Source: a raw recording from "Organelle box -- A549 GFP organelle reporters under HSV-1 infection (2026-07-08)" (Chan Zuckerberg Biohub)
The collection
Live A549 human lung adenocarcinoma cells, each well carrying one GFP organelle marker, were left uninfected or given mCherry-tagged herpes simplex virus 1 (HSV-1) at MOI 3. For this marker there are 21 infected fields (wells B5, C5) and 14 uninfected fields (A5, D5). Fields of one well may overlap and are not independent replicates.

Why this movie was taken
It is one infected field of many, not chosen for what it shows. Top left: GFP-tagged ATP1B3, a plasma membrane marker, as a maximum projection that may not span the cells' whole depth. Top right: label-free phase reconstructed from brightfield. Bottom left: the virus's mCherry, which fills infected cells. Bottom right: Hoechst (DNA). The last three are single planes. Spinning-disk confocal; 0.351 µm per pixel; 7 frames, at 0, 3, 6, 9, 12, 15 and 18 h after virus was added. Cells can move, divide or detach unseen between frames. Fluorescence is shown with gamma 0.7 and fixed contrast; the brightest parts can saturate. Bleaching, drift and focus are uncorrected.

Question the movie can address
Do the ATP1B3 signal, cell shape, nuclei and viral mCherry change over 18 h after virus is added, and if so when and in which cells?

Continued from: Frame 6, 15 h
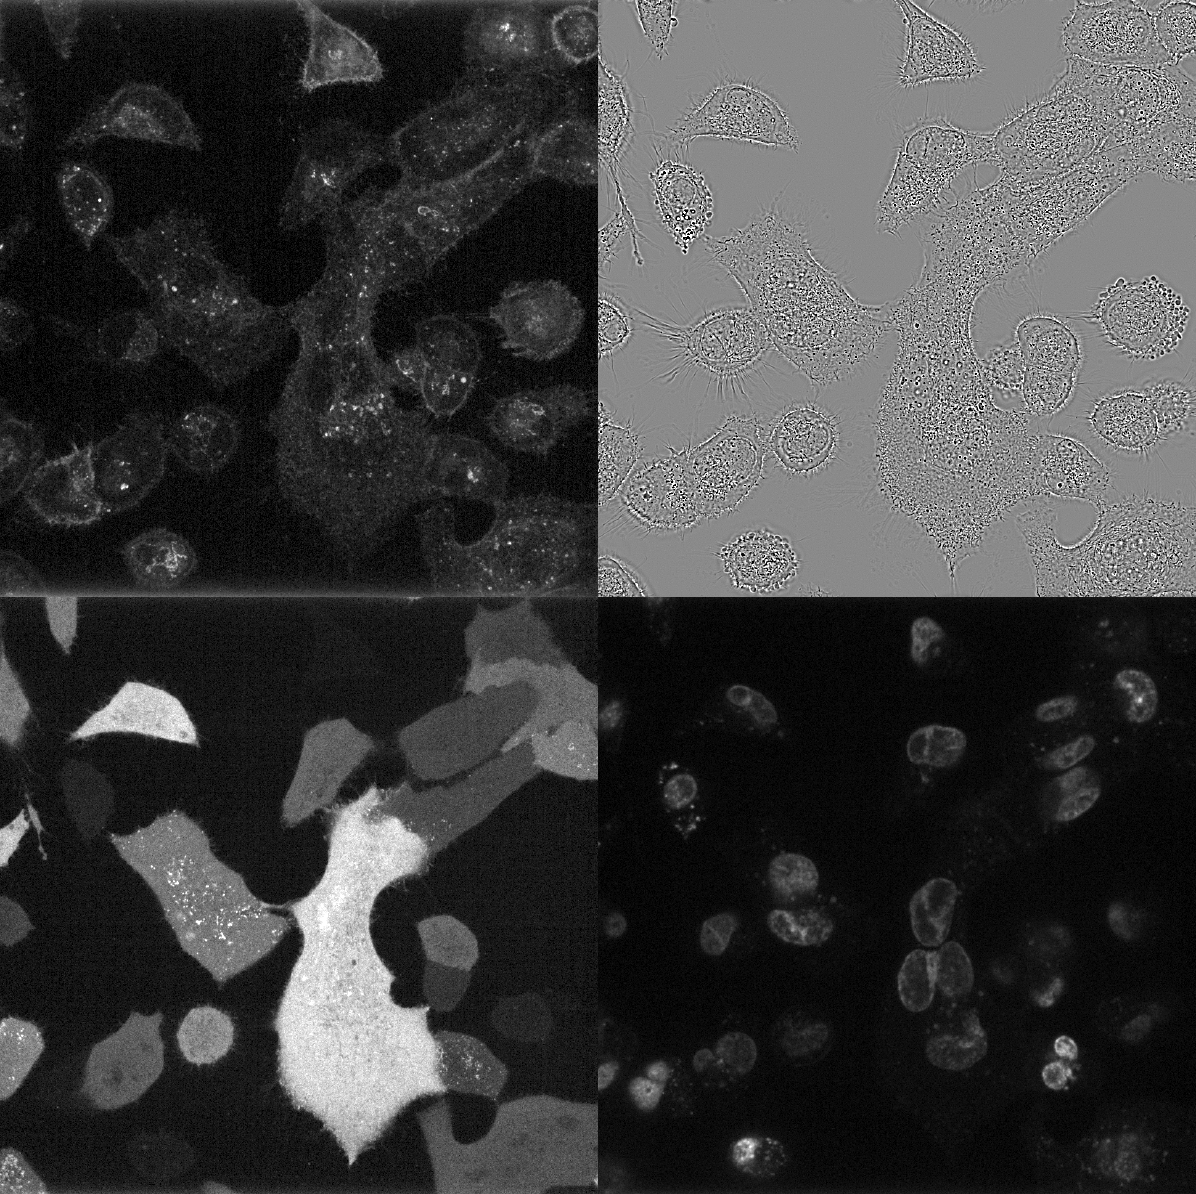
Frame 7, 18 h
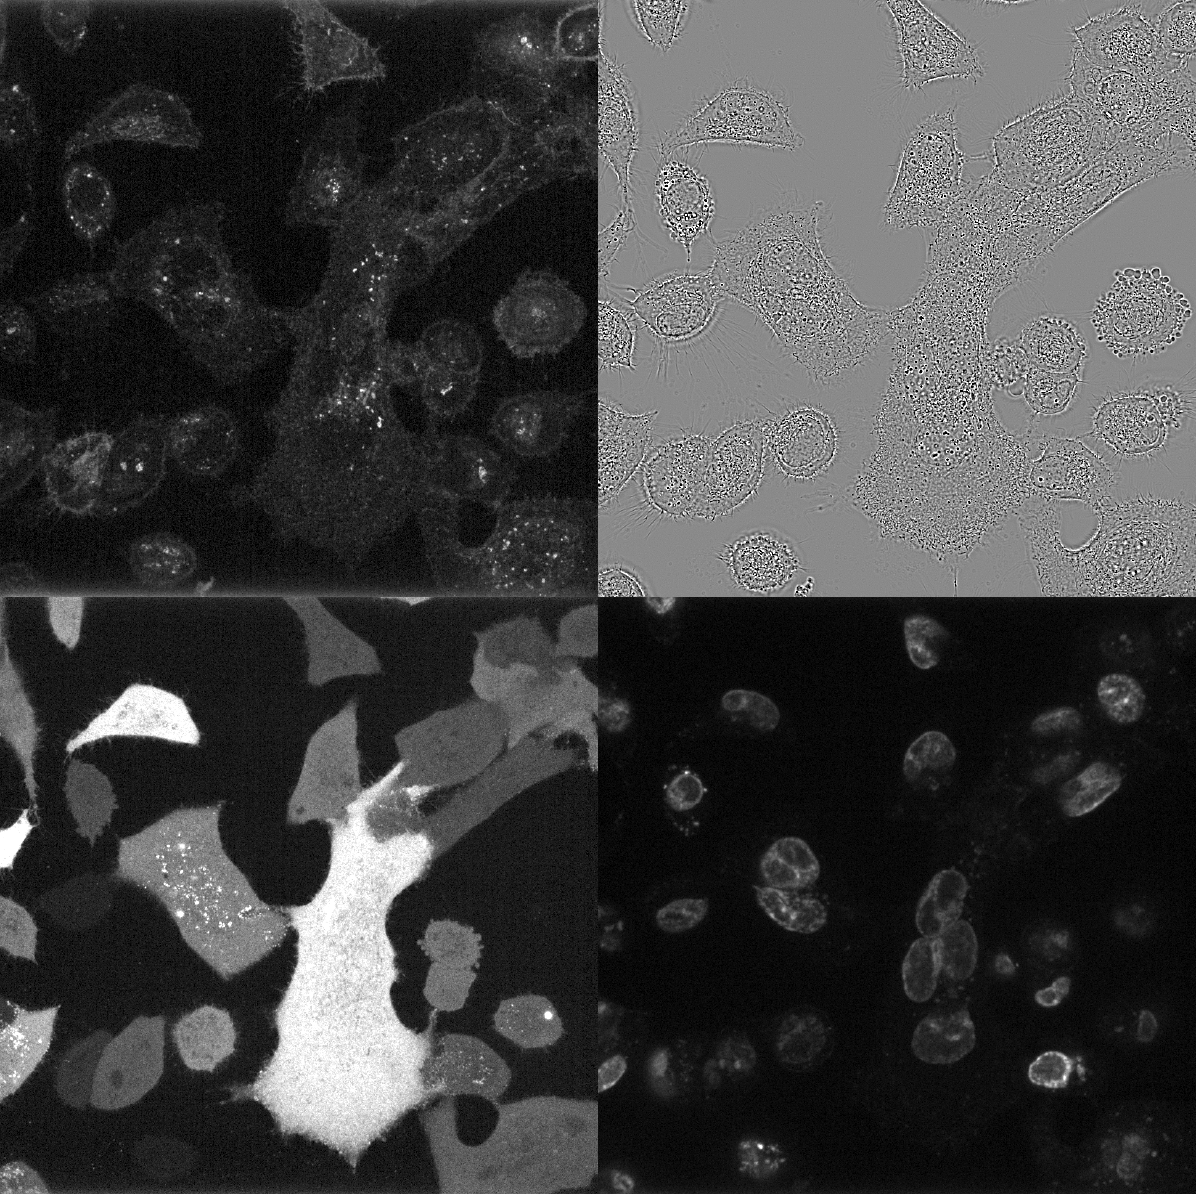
Infection is still recruiting late starters at 18 h. mCherry has risen sharply in the triangular cell at the top edge, barely detectable at 15 h, and in the smaller Hoechst-speckled cell and a rounded cell on the right. It also appears faintly in the left-hand cell that had contracted by 12 h without reporter. Slower entry, delayed expression or secondary spread could each explain this. The fully blebbed cell above the rounded one remains negative, so blebbing alone does not report infection.

The multinucleate cell still adheres, spreading its base and pushing fingers around a neighbour whose sharp mCherry boundary argues against fusion there. The central pair now have similar mCherry, through catch-up expression or cytoplasmic mixing, and the upper one blebs again.

The punctate cell's upper nucleus is now partitioned into dark rounded areas, probably viral replication compartments displacing chromatin, and its mCherry puncta remain coarse. In the multinucleate cell, ATP1B3 puncta extend along the arm, suggesting vesicle transport. Its surface signal stays weak. Across the field ATP1B3 within cells is about one-third of its 0 h level, whereas two uninfected fields kept 73–80%, so the loss goes well beyond what bleaching explains.

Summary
ATP1B3 helps the sodium-potassium pump reach the plasma membrane, while HSV-1 is known to redirect host transcription, membranes and cytoskeleton from its replication sites in the nucleus. At 0 h the A549 cells were mostly spread, with ATP1B3 on surfaces, contacts and perinuclear puncta. By 6 h many had retracted, rounded or blebbed, while mCherry was barely above background in three contracted cells and undetectable in most. Viral expression became clear in a subset at 9 h, with hollowed nuclei whose DNA formed rims and clumps, probably around viral replication compartments. Through 18 h mCherry intensified and late starters joined, while several cells stayed attached or respread. ATP1B3 within cells fell to about one-third of its starting level as puncta persisted or became prominent; uninfected fields kept 73–80%.

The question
The movie, read with two uninfected fields (one from each control well), answers most of this. mCherry is absent at 0 and 3 h, at the limit of detection in three cells at 6 h, clear in some at 9 h, and present in most by 18 h at very different levels. Retraction is clear at 6 h, before detectable mCherry in most cells; covered area fell from about 76% to 53% by 9 h, while both uninfected fields gained area. Retraction therefore goes with the infected well, although mCherry-negative cells also contract or bleb. Nuclear rim-and-clump or compartmented DNA is visible from 9 to 18 h, though single-plane Hoechst limits counting. ATP1B3 shifts from sheet-like surface signal toward dimmer surfaces with puncta. Its loss was 67% here and 72–75% in two other infected fields, against 20–27% without virus. Bleaching cannot account for most of it; reduced synthesis, internalisation, degradation and altered cell thickness remain unseparated. The top-edge cell kept stronger ATP1B3 while its mCherry was barely detectable at 15 h, but it was bright from the time it entered.

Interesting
1. *Contraction can reverse during infection.* The broad cell left of the gap was flat at 6 h, oval at 9 h and spread again at 15–18 h as mCherry rose. Its adhesions and actin probably recovered, or were remodelled by virus; a possible merger with its compact neighbour could also have added membrane. The shape sequence is fairly secure, its cause is not. Image every 10 minutes with actin and paxillin markers, comparing mock, UV-inactivated virus and ROCK inhibition.

2. *Two possible early fusions.* Between 6 and 9 h the multinucleate cell went from three visible nuclei to at least four as the gap cell ceased to be seen separately, and the broad cell went from one to two as its compact neighbour disappeared. Both bodies then stayed evenly filled with mCherry. Viral glycoproteins could have fused them, but large HSV-1 syncytia are best known from mutants (PMC5962101), and overlap or unseen movement remain possible. Confidence is moderate for the first and lower for the second. Mix differently labelled cells, with fusion-blocking anti-gB or anti-gH antibody.

3. *mCherry gathers into coarse puncta in some cells but not visibly in the brightest, where saturation could hide them.* These could be viral assembly sites, aggregates or lysosomes. The pattern is clear, its identity unknown. Stain capsids and LAMP1, with correlative electron microscopy.

